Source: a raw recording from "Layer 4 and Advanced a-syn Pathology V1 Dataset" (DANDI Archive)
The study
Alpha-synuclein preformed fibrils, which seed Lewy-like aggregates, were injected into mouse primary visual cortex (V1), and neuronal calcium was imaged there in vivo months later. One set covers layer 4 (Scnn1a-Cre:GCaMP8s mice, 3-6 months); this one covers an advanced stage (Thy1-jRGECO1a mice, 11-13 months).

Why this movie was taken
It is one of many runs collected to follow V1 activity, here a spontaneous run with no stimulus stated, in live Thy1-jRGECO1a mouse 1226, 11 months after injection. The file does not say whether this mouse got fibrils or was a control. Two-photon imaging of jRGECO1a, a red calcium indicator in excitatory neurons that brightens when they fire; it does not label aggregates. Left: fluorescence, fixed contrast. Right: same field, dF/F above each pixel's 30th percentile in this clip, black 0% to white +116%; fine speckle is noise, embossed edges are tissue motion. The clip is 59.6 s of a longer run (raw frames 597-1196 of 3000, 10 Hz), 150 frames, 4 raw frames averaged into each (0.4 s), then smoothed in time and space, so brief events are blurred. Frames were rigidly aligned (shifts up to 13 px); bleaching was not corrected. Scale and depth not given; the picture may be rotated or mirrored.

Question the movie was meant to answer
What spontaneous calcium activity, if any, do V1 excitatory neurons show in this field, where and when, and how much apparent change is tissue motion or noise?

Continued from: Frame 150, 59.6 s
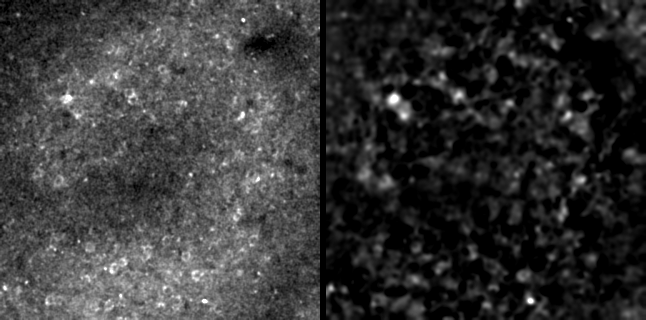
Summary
V1 excitatory neurons admit calcium through voltage-gated channels when they fire, brightening jRGECO1a, then pump it out. Over this minute they mostly fired sparsely, in turn. About seven cells below the dim region switched on together at 15.2 s, probably through shared input. After tissue movement from 16.8 s, the haze of dendrites and axons rose across the field, peaking at 18.4 s near 80% dF/F and ending by 19.6 s; this probably includes calcium, but also much out-of-focus or background light. Neurons joined unevenly, and the strongest outlasted the haze. The haze then fell about 18% below its early level by 22.0-22.8 s and recovered by 24.4 s, followed by staggered firing and rotating sparse bursts. Weaker haze rises peaked near 42.4, 45.2 and 49.6 s. Adjacent neurons burst in turn at 42.0-44.0 s. From 48.0 s lost alignment, not a new movement, offset the picture from its baseline, yet cells changing in place showed that sparse firing continued to 59.6 s.

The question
The movie answers this partly. It clearly shows sparse, unsynchronised spontaneous bursts, commonest below the dim region and on its flanks. The best evidence is cells changing among stable neighbours: one neuron bursting at 0.0, 7.6 and 28 s, and the touching pair at 43.2-44.0 s. The large event at 18.0-19.2 s is less secure, because it followed movement and the added light was almost uniform, even in the vessel-like gap. The rise at 42 s came with the tissue nearly still and lit several of the same neurons, so shared neural input is more credible there. Motion dominates at 16.8-17.6 and 44.8-45.2 s. Similar plane offsets recur near 19-20, 25 and 46 s, and some cells bright then lie just off the usual plane. Offsets after 48.0 s come from lost alignment. Fine speckle is noise. Motion's exact share cannot be separated without a calcium-insensitive label, and fibril effects cannot be judged.

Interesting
1. Haze and movement are not locked together. Movement led the rise at 18 s and accompanied the one at 45 s, but the recovery from 22.8 s began before the tissue moved, and the 42 s rise came with almost none. One neuron below the dim region brightened at 18, 24.4, 42 and 47.6 s, each time with a haze rise. Arousal could drive such shared input, though in darkness running modulates V1 excitatory cells only weakly (PMC5030095). Confidence in the timing is high; in a neural cause, moderate. Record running, pupil and a calcium-insensitive fluorophore alongside.

2. Touching neurons behave differently. One joined the haze rises; its neighbour fired alone at 34, 40, 53, 56 and 58 s and just after it at 43 s. Confidence in separate bursts is high; in coupling, low, from a single sequence. Test pairwise timing against shuffled data over the full run, then stimulate one cell while recording the other.

3. After the large event the field falls to its dimmest, at 22.0-22.8 s, by nearly the same fraction everywhere, with cell outlines losing about half as much. This could reflect inhibition, synaptic depression or falling arousal, mixed with depth, optical or blood-related dimming. Another run from this mouse also shows a haze rise followed within about 2.5 s by a dip. Confidence in the dip is high; in reduced firing as its cause, low to moderate. Check with depth tracking, vessel diameter and interneuron imaging.

